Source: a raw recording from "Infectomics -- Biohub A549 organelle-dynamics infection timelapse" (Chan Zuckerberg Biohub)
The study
Live A549 human lung adenocarcinoma cells carrying fluorescent reporters were filmed in 3D on Mantis, a combined label-free and light-sheet microscope. One well was left uninfected, one received dengue virus (MOI 5) and one Zika virus (MOI 5), with 81 fields filmed per well. The collection pairs label-free and fluorescence images of cells over time with and without infection.

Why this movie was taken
It is one field of the uninfected control (no virus or vehicle added), not chosen for what it shows. Left panel: fluorescence, green = CAAX-mScarlet (plasma membrane), magenta = H2B-IFP (nucleus). Right panel: label-free phase of the same field, a single plane. There are 11 frames, 120 min apart, from 5 h to 25 h after the other wells were infected, taking the archive's 'hours post perturbation' as the first frame. Scale 0.260 µm per pixel. The fluorescence is a projection that may not span the cells' whole depth, shown with gamma 0.7 and fixed contrast; the brightest parts can saturate. Bleaching, drift and focus are not corrected. Fields of one well may overlap. No channel reports infection.

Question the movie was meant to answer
How do the membrane, nuclei, and the shape, number and arrangement of uninfected cells behave over these 20 h, as a reference for the infected wells?

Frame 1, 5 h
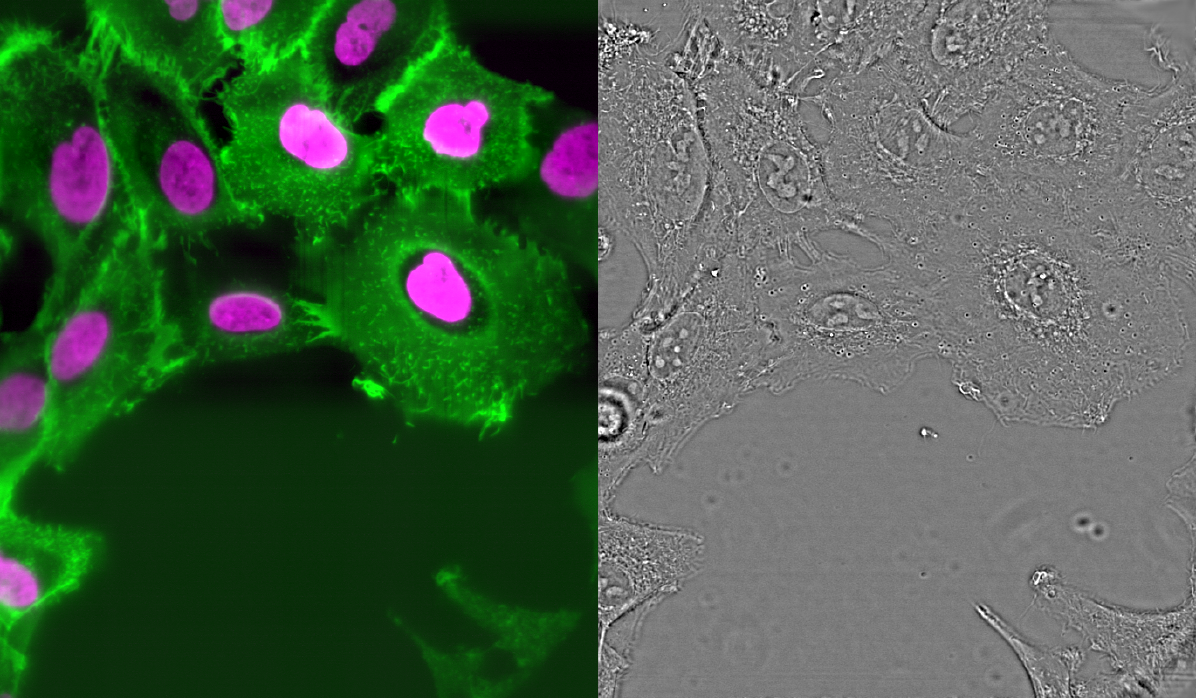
These A549 cells, a lung adenocarcinoma line with alveolar type II-like features, form a loose epithelial sheet beside bare substrate. Lipid-anchored CAAX-mScarlet marks the plasma membrane, while H2B-IFP is built into chromatin, so together they report cell outline, surface folding, nuclear shape and division. In other work, A549 cells spread through actin-driven lamellipodia, hold neighbours with cadherin junctions and divide roughly once a day. Without virus, this well shows how much migration, division and death to expect before blaming dengue or Zika.

At 5 h the sheet is well attached and spread. About a dozen nuclei are at least partly in view, all with decondensed interphase chromatin and none with mitotic figures. Several are notched or lobed, so irregular nuclei already exist without infection. CAAX highlights cell borders, fine finger-like processes bridging neighbours, and short surface projections, probably microvilli or small ruffles. Phase shows nucleoli and granular organelles gathered around nuclei, with thin, flat lamellae reaching into the gap; the membrane signal misses part of these, probably because the projection does not capture the lowest, thinnest cytoplasm. One rounded body at the sheet's left margin could be a detached, dying or dividing cell. Whether the free edge is advancing cannot yet be judged.

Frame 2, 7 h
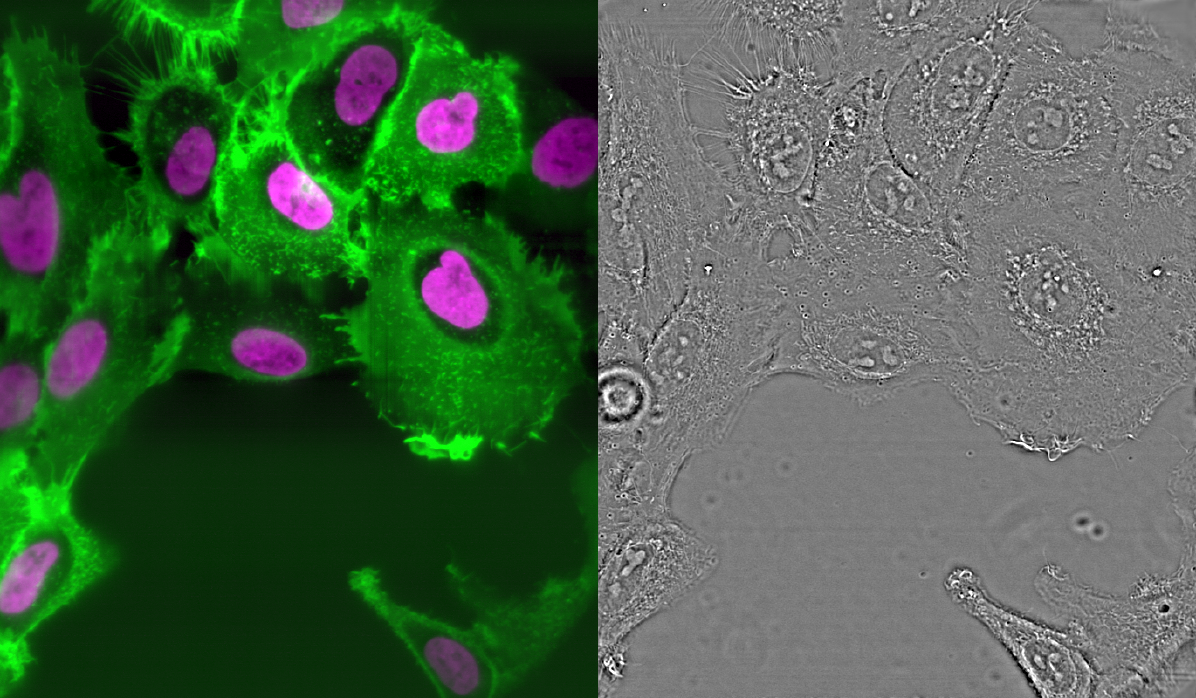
The cells are crawling individually while the sheet stays mostly connected, and parts of its free edge now advance. The large front cell has pushed its margin several micrometres into the gap, and CAAX brightens in a folded ruffle there; actin-driven protrusion is the likely engine. The front cell beside it carries its nucleus about 12 µm gapward, with less obvious edge advance.

Behind them, the brightly labelled cell moves roughly 16 µm toward the front and fills much of an internal opening. At the upper left, neighbours part instead: one nucleus moves about 18 µm away while fine straight membrane strands span the new spaces, probably retraction fibres still anchored to substrate or neighbours. A separate cell extends a narrow process into the gap from below.

No mitotic figure appears, and the notched nuclei persist, so that shape is not a brief stage of division. The rounded body also remains without visible daughters, making a detached or dying cell more likely than a dividing one.

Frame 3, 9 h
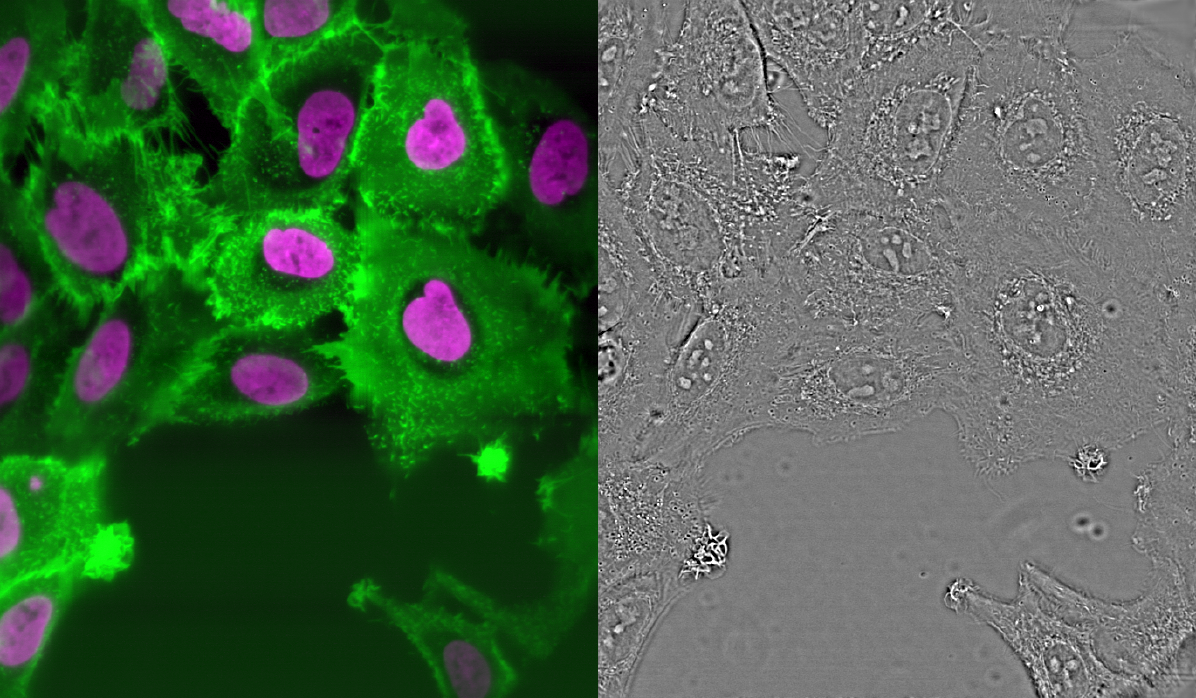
The sheet keeps advancing into the gap, and the cell bodies now follow. In the large front cell, the nucleus moves about 9 µm gapward while keeping its lobe. The front cell beside it also advances its margin by roughly 11 µm, catching up with its earlier nuclear movement. The brightly labelled cell behind follows by about 14 µm.

The large cell's broad ruffle is replaced by a compact tuft of folded membrane. A cell newly in view at the lower left carries a larger one. These are probably actin-driven folds that failed to adhere and piled up; both cells remain spread, which argues against apoptotic blebbing.

At the upper left, the cell with trailing fibres probably moved about 25 µm away, as neighbours shifted in behind it, although two-hour gaps make identities uncertain.

The newcomer has a small H2B-positive body beside its nucleus, possibly a micronucleus, a defect that would have arisen without virus. No mitotic figures appear, so changes in nuclear count here are more likely migration across the field's borders.

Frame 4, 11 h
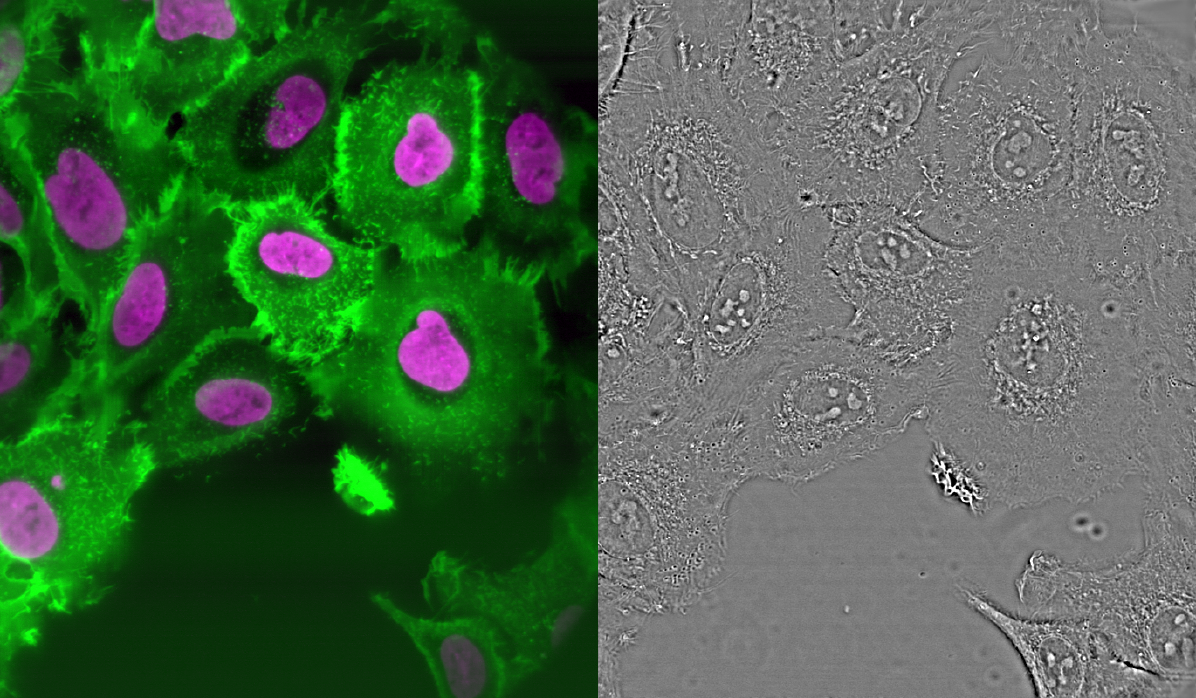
The sheet keeps closing on the gap, but its cells do not move as one stream. The large front cell carries its lobed nucleus about 8 µm gapward and pushes its thin margin forward by roughly 10 µm. Its neighbour also advances its edge by roughly 10 µm, while its nucleus shifts about 11 µm obliquely, away from the large cell. Behind them, one nucleus appears to move about 18 µm away from the gap, and the brightly labelled cell extends its front while its nucleus barely moves.

The folded tufts are transient. The lower-left cell has lost its tuft and now spreads a broad, finger-edged lamella, whereas the large cell carries a bigger tuft about 33 µm along its margin, either newly formed or displaced. Both fit shifting actin protrusion without cell damage.

The upper-left openings have mostly closed and their strands largely gone, so that separation was temporary. The possible micronucleus persists beside its nucleus. No mitotic figure is visible; nuclei missing near the borders have probably left the field.

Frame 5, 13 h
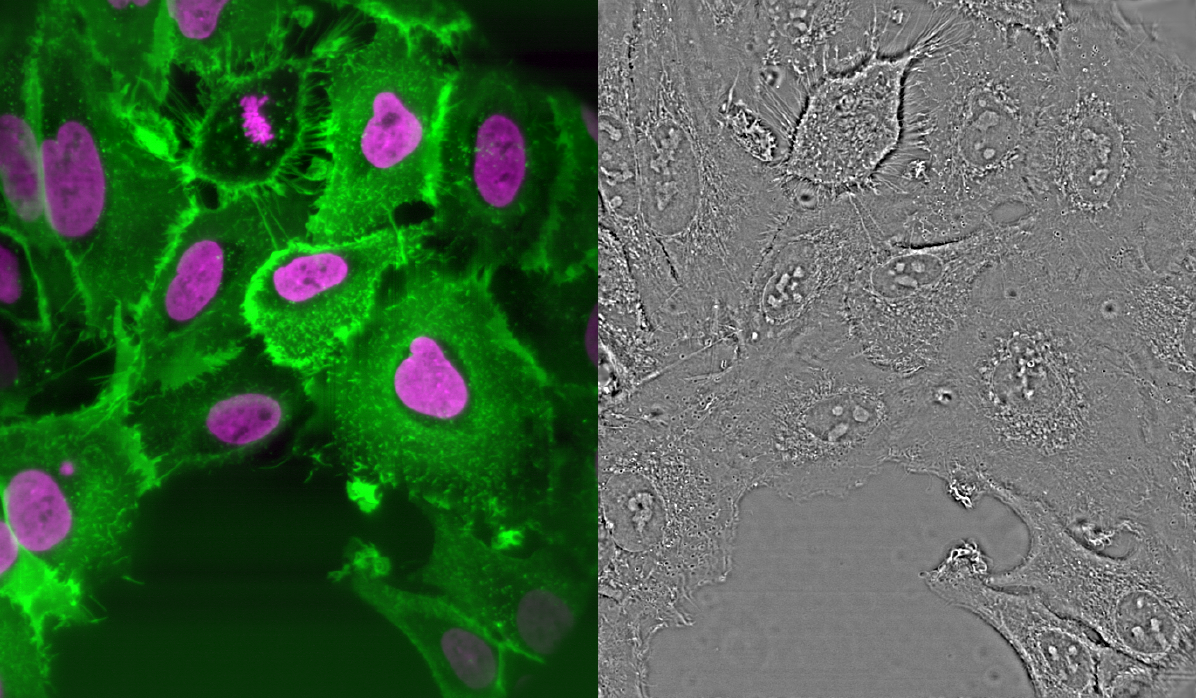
The first clear mitosis appears in this field, so division joins migration in the uninfected baseline. A cell in the upper sheet, probably the one that held an intact, notched nucleus with nucleoli at 11 h, now has its H2B condensed into a ragged bar about 13 µm long, with no nucleoli or nuclear outline. This fits late prometaphase or metaphase seen edge-on, with chromosomes probably being held by a spindle that is not labelled here. The cell has drawn in its margin and begun to round up, while dense retraction fibres still tether it to its surroundings. In other cells, such fibres guide spindle orientation and respreading [PMC7614879].

Meanwhile, the gap narrows from both sides. The large front cell's nucleus advances about 7 µm, and a lower-right cell spreads upward to meet or nearly meet its margin, leaving a rounded pocket; folded membrane tufts persist on both cells. The brightly labelled cell also moves gapward, trailing thin strands behind it. The possible micronucleus travels with its nucleus, supporting that they share a cell.

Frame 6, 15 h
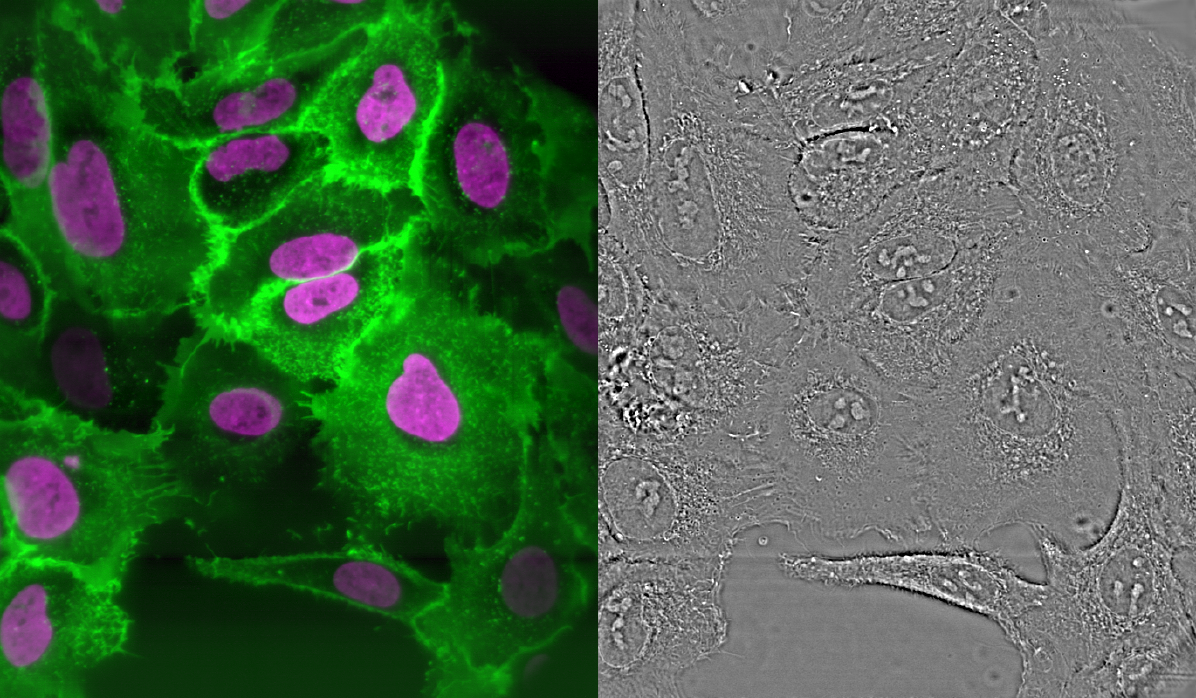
The mitotic cell has completed division, and its probable daughters are already back in interphase. In its place lie two similar-sized, curved nuclei about 13 µm apart, with decondensed chromatin and visible nucleoli, separated by a CAAX-labelled border and a dark cleft in phase. Anaphase, cytokinesis and nuclear reassembly therefore fell within two hours. The daughters lie across the expected division axis, given the earlier chromosome bar, so the spindle or the daughters probably rotated. Most retraction fibres have given way to neighbour contacts as the daughters respread; the lower one remains more compact.

The second close pair of nuclei is probably not sisters: the neighbour of the brightly labelled cell appears to have carried its nucleus about 31 µm against their shared border, and their membrane labelling still differs.

The two front cells keep spreading ahead of their nuclei. The large one advances its margin about 9 µm and its nucleus about 6 µm, whereas its neighbour pushes its thin edge nearly 20 µm with its nucleus almost still. From the lower right, a spindle-shaped cell crosses the gap, its nucleus moving roughly 32 µm behind a long leading process. The earlier membrane tufts have gone, again showing that they are temporary.

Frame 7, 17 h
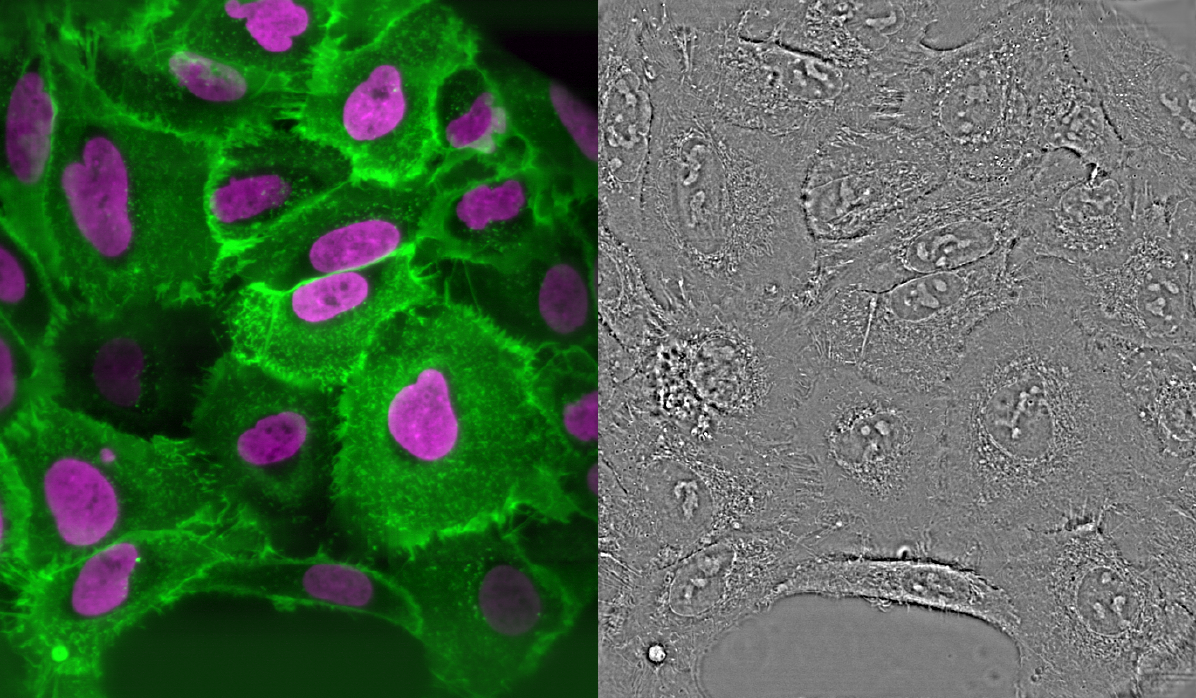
A second division has probably finished in the upper-right sheet. The single smooth, oval nucleus there at 15 h has been replaced by two smaller, irregular nuclei about 21 µm apart, centred on its old position. Their notched outlines fit recently rebuilt nuclei, but mitosis itself fell between frames, and one nucleus could instead have migrated in.

The earlier daughters are separating by crawling: their nuclei go from about 13 to 33 µm apart, each cell now spread, with fine strands between them. The non-sister pair stays pressed together, yet the upper nucleus slides about 11 µm along the shared border.

The gap is now bridged. The spindle-shaped cell's leading process has reached the lower-left cell, whose nucleus moved about 24 µm toward it, and the pocket behind has filled. The remaining edge is a smooth concave arc, suggesting actomyosin tension between two anchored ends, though actin is unlabelled. The possible micronucleus persists, and its cell remains spread.

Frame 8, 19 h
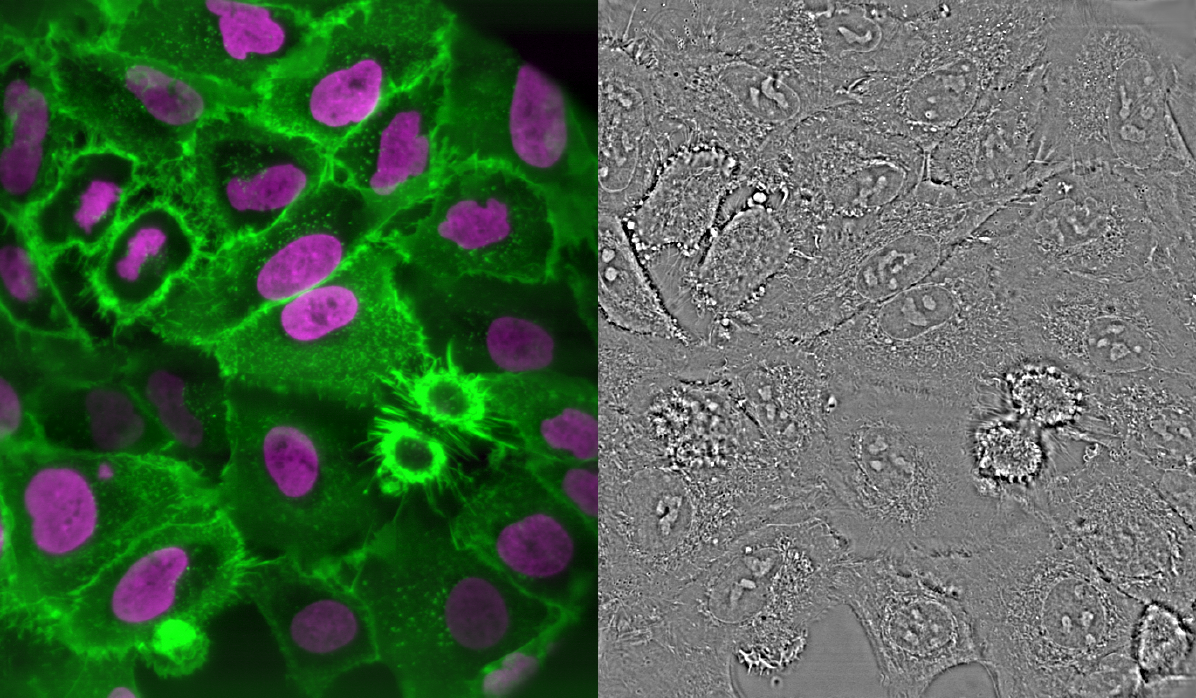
Two more cells have probably divided, now caught at different stages of exit. The large front cell has withdrawn its spread membrane, and two similar rounded bodies about 17 µm apart sit centred where its lobed nucleus was. Their phase cleft fits cytokinesis, and their dense CAAX-labelled fibres mark the former footprint. H2B is missing from both, so chromosome separation is unconfirmed; the chromatin probably lies above the projected depth. The symmetric pairing, without obvious fragmentation, argues against apoptosis.

In the upper left, two small, dense, ragged nuclei, also about 17 µm apart, replace one large elongated nucleus. They lack clear nucleoli and lie in separate, partly flattened cells, fitting late telophase or early G1, slightly further along.

Meanwhile, the bridging spindle-shaped cell shortens, broadens and carries its nucleus about 12 µm into the gap, so its tension-like arc was temporary. The lower-left cell forms another large membrane tuft while remaining spread. Its possible micronucleus-bearing neighbour also remains spread.

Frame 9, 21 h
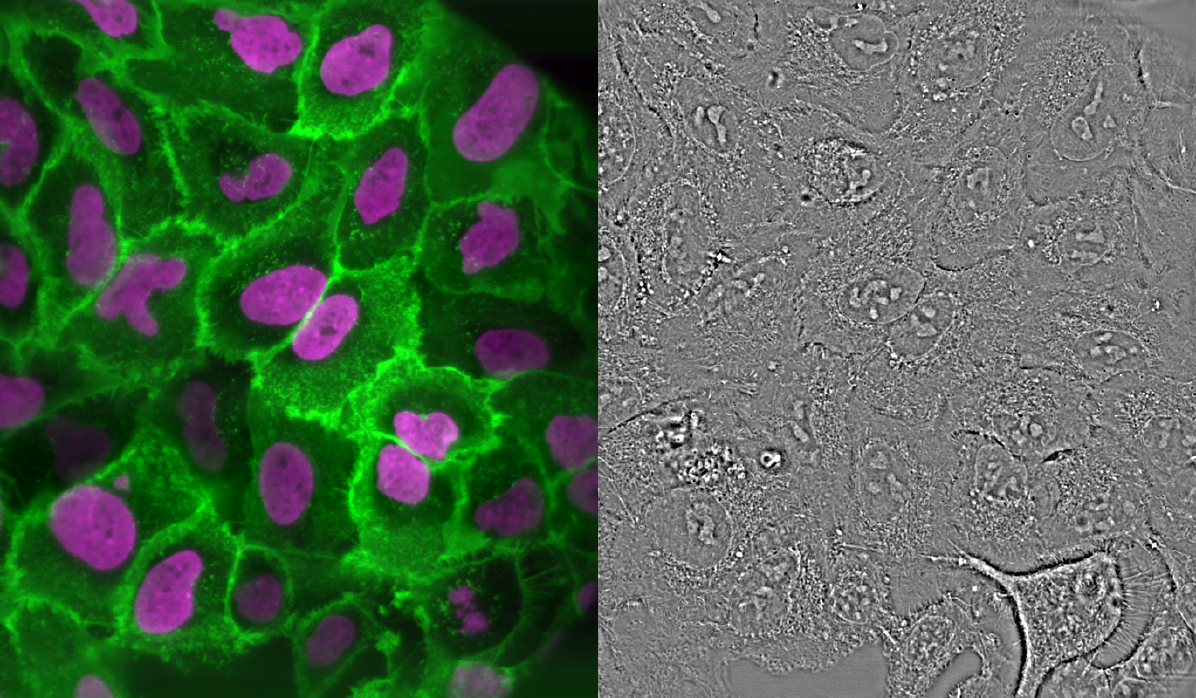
The large front cell's division is now confirmed. Its two rounded bodies have flattened into joined daughters, each with a rebuilt H2B-labelled nucleus; these lie about 12 µm apart on either side of a new CAAX-labelled border. Adhesion and cortical relaxation after mitosis probably drive this respreading.

The upper-left daughters have also spread, and their small, dense nuclei have roughly doubled in area. One nucleus is now deeply branched, suggesting that uneven nuclear reassembly or squeezing during respreading can create the irregular shapes seen in this uninfected well.

The spindle-shaped cell that bridged the gap has probably divided too. Two small nuclei about 21 µm apart, alike in area and matching its dim H2B level, now flank its former nuclear position in separate bordered cells; mitosis itself fell between frames, so migration is not excluded.

To its right, a cell that probably held an oval interphase nucleus now contains ragged H2B clumps. It has drawn in its margins, leaving taut processes and fine retraction fibres. Prometaphase is likely, but early death with chromatin fragmentation remains possible. The lower-left tuft has disappeared while its cell stays spread, and the possible micronucleus persists.

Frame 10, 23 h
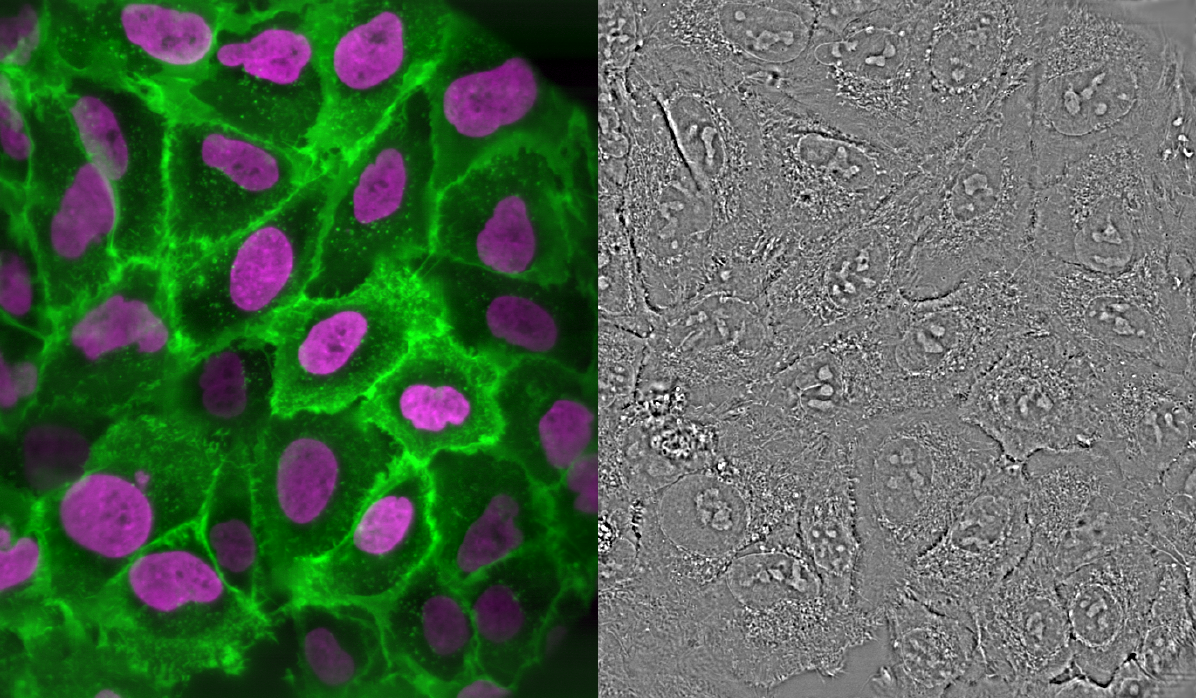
The sheet now completes its latest division and closes most of the remaining gap. At the lower right, two similar interphase nuclei about 14 µm apart, with a membrane border between them, have replaced the ragged H2B clumps. That supports prometaphase over early death at 21 h, although one nucleus could have migrated in. The retraction fibres have given way to spread cells and new contacts.

The large front cell's daughters crawl apart, their nuclei going from about 12 to 33 µm, much as the first sisters did after dividing. One nucleus is now a fairly smooth oval while its sister stays notched, so reassembly does not fix the same shape in both. The upper-left branched nucleus has become more compact, so its branching was largely temporary, probably reflecting external squeezing or continued remodelling.

The non-sister pair also separates, from about 14 to 27 µm, so that close contact was temporary. A broad, ragged lamella from the lower-left cells covers more substrate, leaving little open space. The possible micronucleus still accompanies its spread cell.

